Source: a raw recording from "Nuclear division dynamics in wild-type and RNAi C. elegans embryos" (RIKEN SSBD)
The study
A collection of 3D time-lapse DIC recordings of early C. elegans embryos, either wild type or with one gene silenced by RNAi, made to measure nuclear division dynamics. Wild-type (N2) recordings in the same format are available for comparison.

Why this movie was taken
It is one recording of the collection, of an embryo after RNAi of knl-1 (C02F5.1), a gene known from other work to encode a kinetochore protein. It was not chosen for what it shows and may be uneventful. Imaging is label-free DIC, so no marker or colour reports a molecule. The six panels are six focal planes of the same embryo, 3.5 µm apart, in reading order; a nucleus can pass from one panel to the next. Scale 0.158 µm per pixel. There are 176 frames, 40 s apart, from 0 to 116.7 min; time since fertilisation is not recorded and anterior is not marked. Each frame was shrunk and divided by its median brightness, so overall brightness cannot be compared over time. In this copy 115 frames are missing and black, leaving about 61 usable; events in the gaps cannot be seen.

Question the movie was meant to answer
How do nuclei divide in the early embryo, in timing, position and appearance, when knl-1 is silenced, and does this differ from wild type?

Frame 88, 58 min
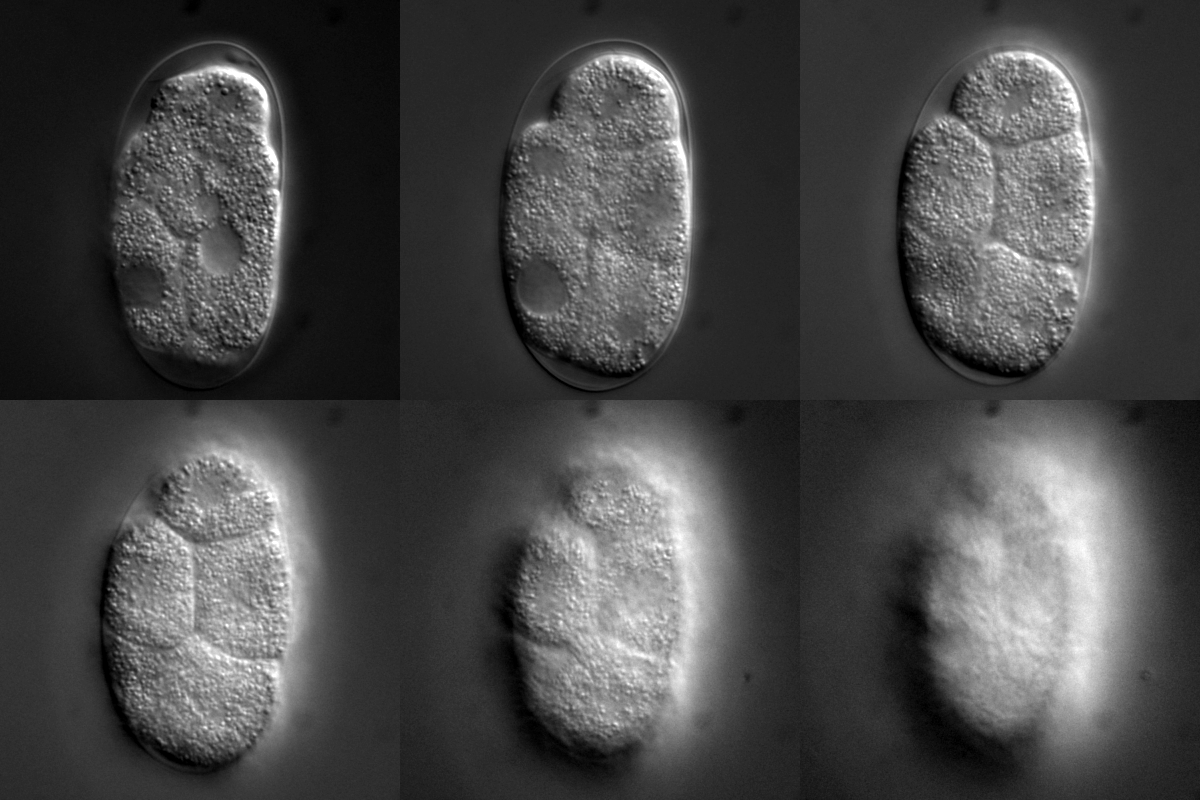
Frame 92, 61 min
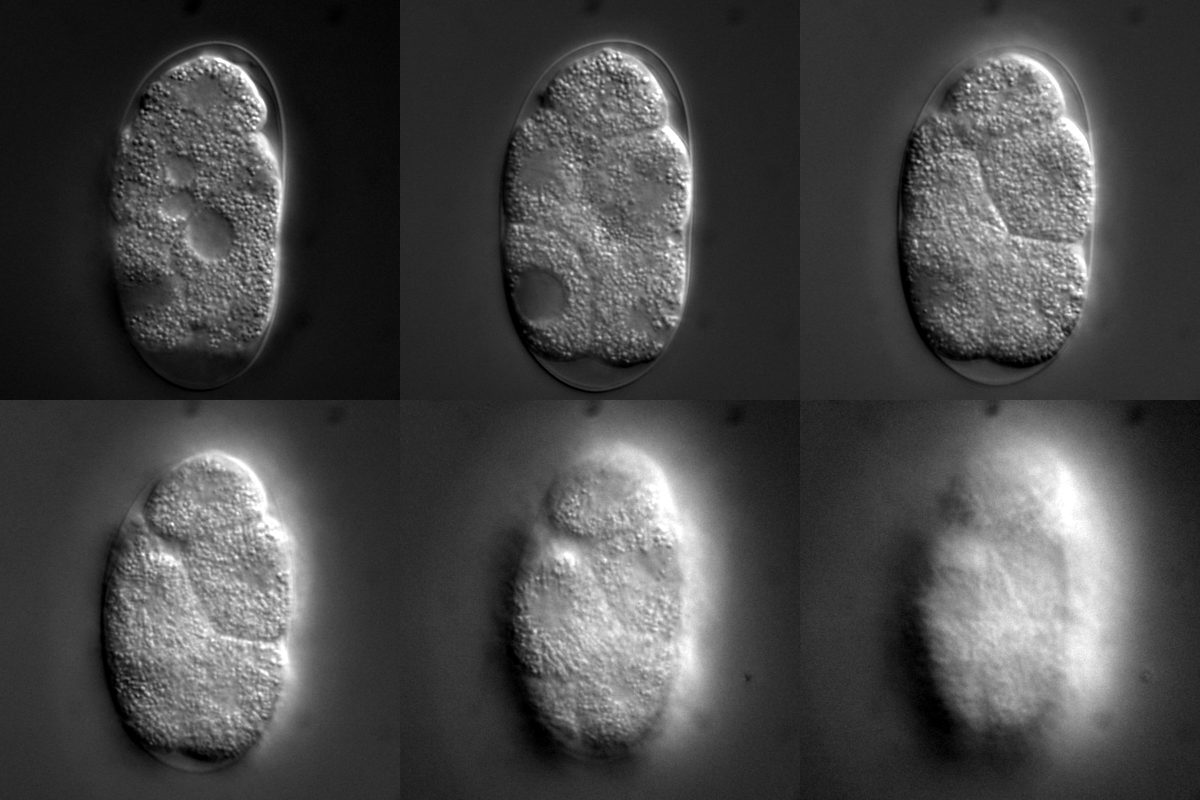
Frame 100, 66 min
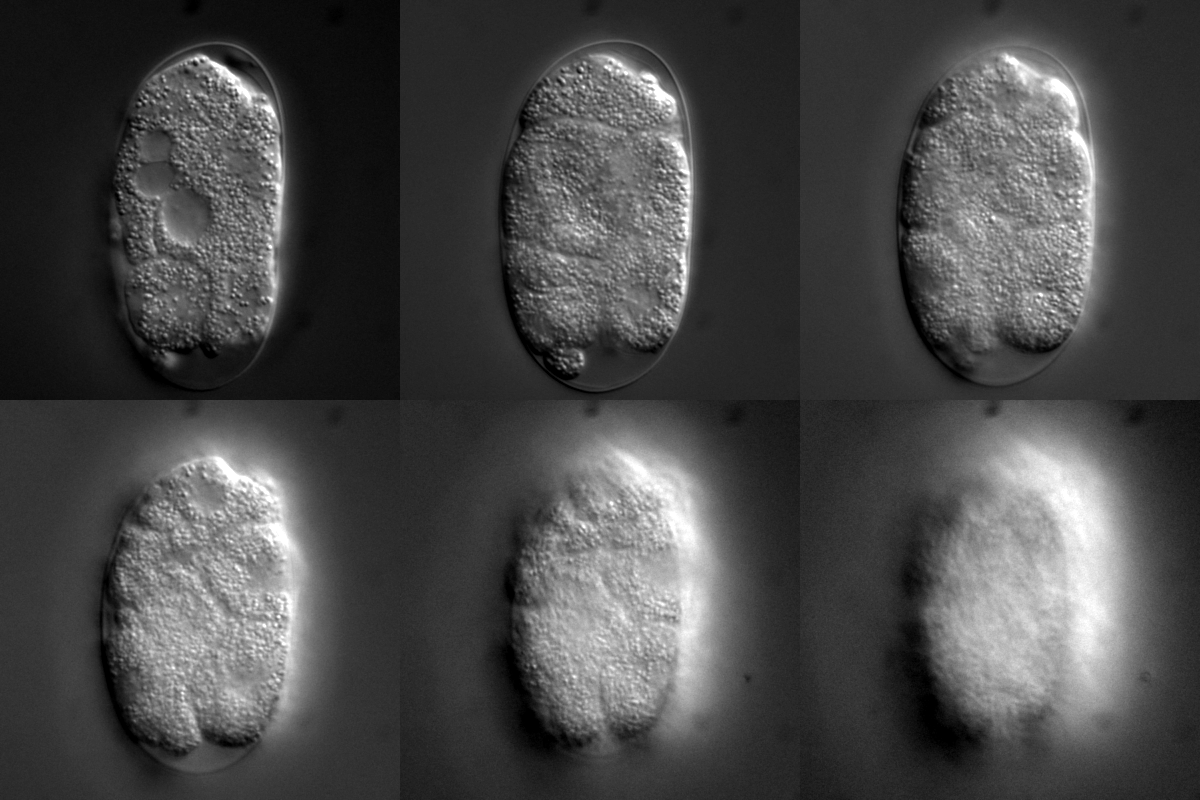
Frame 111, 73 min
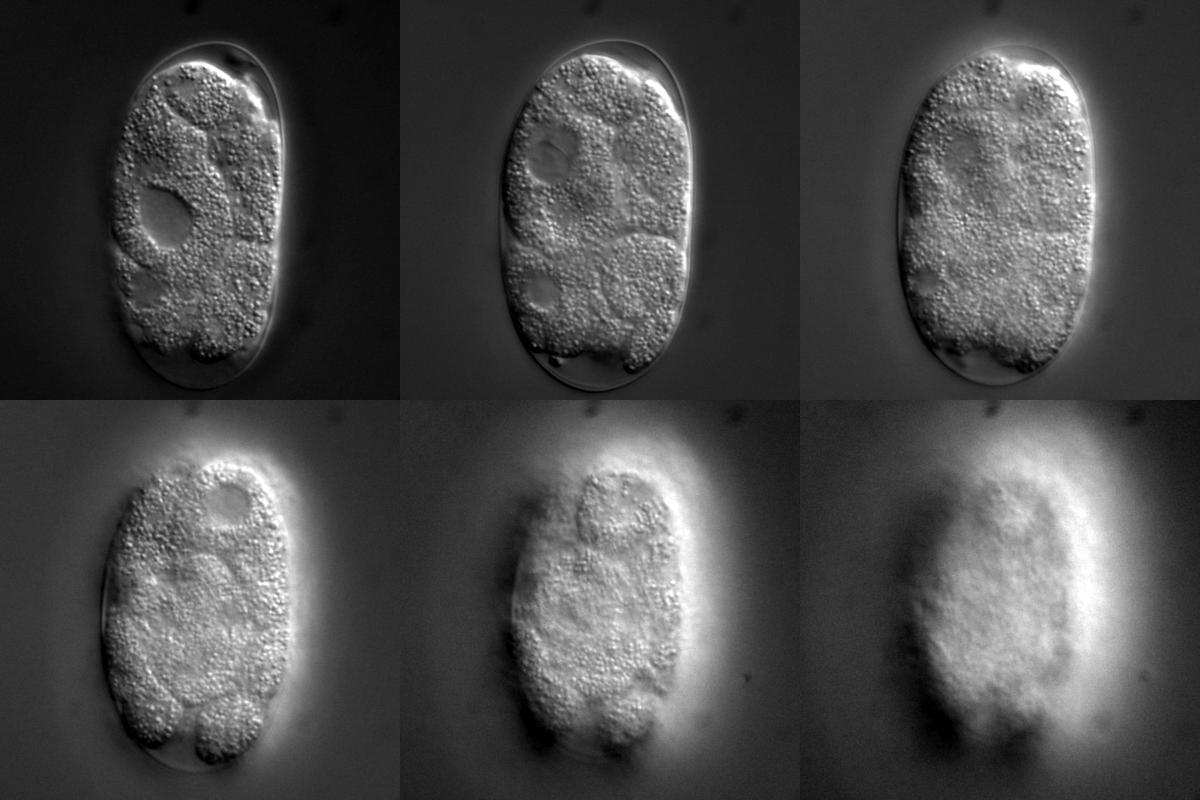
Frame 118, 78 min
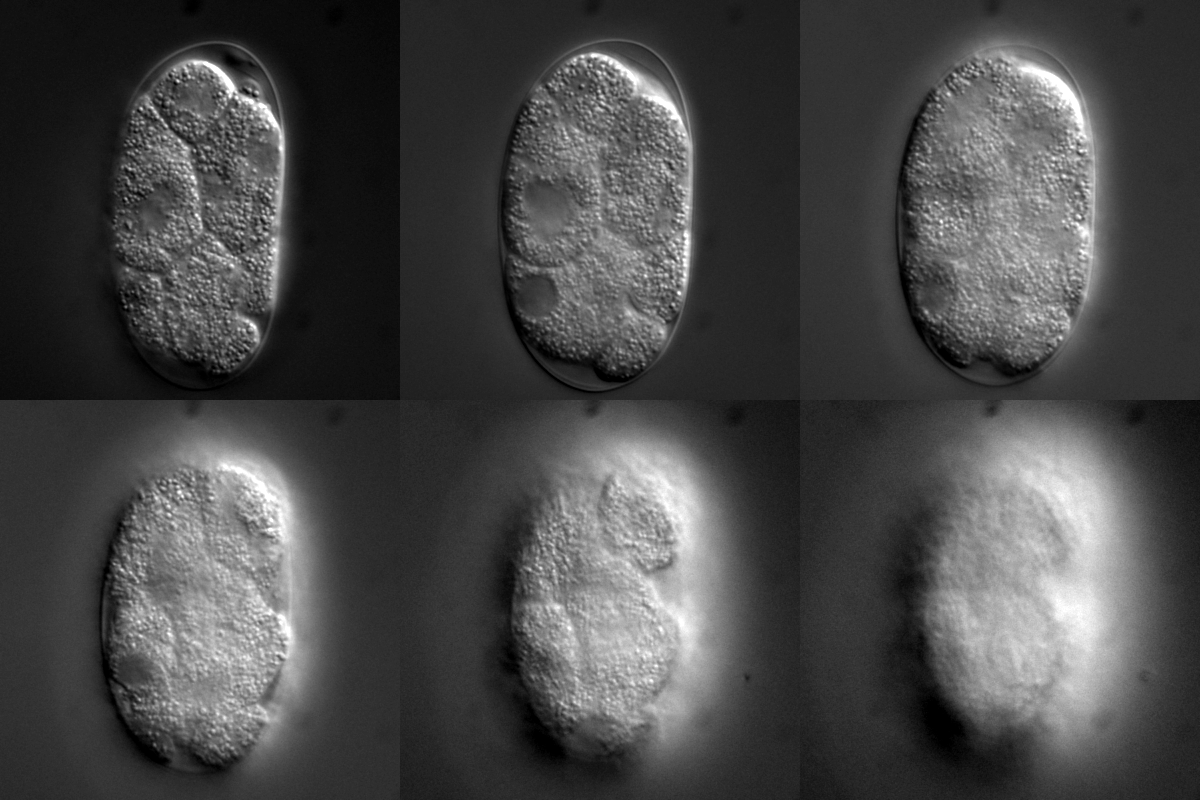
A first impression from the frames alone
A deep EMS furrow and its partial wall may have regressed around nuclei sitting in the cleavage plane, leaving one multinucleate cell. Seen: at 52.7 min a two-sided furrow pinches EMS with a granule-free zone running through it. At 58–66 min two or three sharply bordered clear nuclei touch at that site, and a short wall ends at the chain without passing between them. By 68–73 min the wall is not visible and one outline seems to enclose all three. At 78 min one rounded region loses its nuclear edges. Known: unresolved chromatin bridges can make C. elegans cytokinesis fail (PMC5820297). Inference: chromatin not pulled to the poles without KNL-1 was enclosed by envelopes in the midzone and blocked or reversed furrow closure, while earlier divisions in the same embryo closed. Why EMS would fail when AB and P1 did not is unexplained; accumulated aneuploidy or the smaller distance between reforming nuclei are possibilities. The main rival is a wall that tilted or left focus.

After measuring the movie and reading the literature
Cell division possibly undone by stuck nuclei
In one worm embryo lacking a chromosome-pulling protein, a cell pinched almost in two while its nuclei lay touching at the pinch; 25 minutes later they seem to have entered one shared division, but the movie does not show whether the pinch came undone.

Furrow regression is not shown. It rests on one division in one embryo, no second knl-1 movie exists here, and membrane and chromatin are unlabelled.

KNL-1 is part of the kinetochore; embryos without it fail to pull chromosomes to the poles and rebuild several unequal nuclei per cell (established knowledge). One cell here already has two unequal nuclei at 35 min. The question is whether EMS also failed to finish dividing.

The start is real. At 50.7 min EMS has two clear polar zones; two minutes later a two-sided furrow has narrowed it to a neck about 4.5 µm wide in the shallowest plane, with a granule-free strip through it. Then 5.3 min are black. In 11 of 11 usable frames from 58 to 73 min a chain of unequal nuclei, the largest about 6.8 µm, lies at that site. In 5 of 11 a short wall ends at the contact between the large and middle nuclei.

From 68 min that wall is absent in 3 of 3 frames. This is weaker than it looks: it was also unclear in 3 of 3 frames at 59-61 min and then visible again, and walls between separate N2 cells often vanish from single planes. Planes are 3.5 µm apart, so sampling alone could hide it.

The best evidence for one shared cell comes at 78 min: all sharp nuclear edges are gone, one rounded cell contains one clear zone, and no leftover nuclei are seen nearby. Two separate cells would be expected to show two zones or an intact nucleus. I put a shared cell at about 60%. The triangular zone at 78.7 min would fit extra spindle poles, or three nuclei dissolving together.

Size speaks against an undivided EMS. The mitotic section is 141 µm² against 400-522 µm² for EMS, and by 79 min a notch separates a body without an obvious nucleus from it. The furrow may have closed with every nucleus on one side. I put true regression at about 35%.

No similar chain was noticed in sampled frames of four N2 movies, none followed frame by frame through EMS division. Cytokinesis failure linked to unresolved chromatin is already reported in C. elegans: 32% of 19 lem-3; slx-4 embryos, and a 2013 paper on chromatin bridges could not be opened. Cell-to-cell differences are known in mutants of the division machinery. What remains new is one possible case after knl-1 RNAi; membrane and histone markers would settle it.

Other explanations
(a) MS and E stayed separate and the wall tilted or left focus, about 35%. For: planes 3.5 µm apart; the large nucleus is in plane 1 and the small ones in plane 2 at 71-73 min; the wall was already unclear in frames 90-93 and came back; N2 walls also vanish from single planes; 4.7 min are missing before frame 118. Against: at 71.3 min the nuclei are displaced mostly sideways (about 7 µm sideways, hand estimate, against 3.5 µm in depth), so a wall should be steep enough to see; separate cells should give two mitotic zones or a leftover nucleus at 78 min.
(b) The furrow closed with all nuclei on one side, leaving a daughter with little or no chromatin, about 25%. For: mitotic section about 0.3 of EMS; a body without an obvious nucleus beside it; at the next division nuclei again seem to lie in the upper daughter, none clearly in the lower. Against: at 58 min the small nuclei lie above the wall end and the large one below; the neighbouring body could be an AB descendant.
(c) Wrong lineage, or the short wall is a boundary with an AB cell, about 5%. It would leave several nuclei per cell but remove the failed-wall story.
(d) Imaging artefact producing the chain: unlikely. The panels are single focal planes, not projections or averages, and the chain persists in 11 of 11 usable frames. But shrinking, 3.5 µm plane spacing and 115 missing frames could produce the apparent loss of the wall; that part is counted under (a).

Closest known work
Nearest opened: PMC5820297 (passages read). In 32% of lem-3; slx-4 C. elegans embryos (n = 19) cytokinesis failed, giving binucleate cells and highly abnormal later mitoses. Same: failed partition linked to unresolved chromatin, abnormal next mitosis. Differs: DNA-repair double mutant, not loss of an outer kinetochore protein; EMS not singled out in the passage read. Left as new, if real: one possible case after knl-1 RNAi, in EMS.
PMC3712122 (Bembenek 2013; tried, not in open collection): title says condensin and the spindle midzone prevent cytokinesis failure induced by chromatin bridges in C. elegans embryos; known from reference lists only. Probably the nearest precedent, unread.
PMC8160109 (passages read): review; unresolved chromatin bridges can cause cytokinesis failure and polyploidy.
PMC11536048 (passages read): in four-cell centralspindlin and CPC mutants, ABa, ABp and EMS complete cytokinesis only 0-34% of the time against 42-98% in P2. Same: failure differs by cell. Differs: the division machinery itself is disabled.
PMC8714079 (passages read): knl-2 RNAi gives a kinetochore-null phenotype; no furrow regression in the passages read.
PMC4891019 (abstract only): human cells, cytokinesis regression giving multinucleate cells and multipolar mitosis.

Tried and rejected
Oriented line filter for walls: missed walls plain to the eye and responded to granules and nuclear rims; blanks not used. Automatic segmentation by granularity: large nucleus usable in frames 89-90, often merged or mixed with outside-embryo regions elsewhere. Volume estimates: dropped for section areas, because part of the embryo lies above plane 1. Counting every cell to find a missing MS or E: attempted by eye on all planes, unreliable at this spacing. Counting spindle poles at 78-81 min: suggestive, not decisive. Corrected from my first draft: the chain is in 11 usable frames, not 12, and the wall's disappearance between frames 90 and 93 was left out.

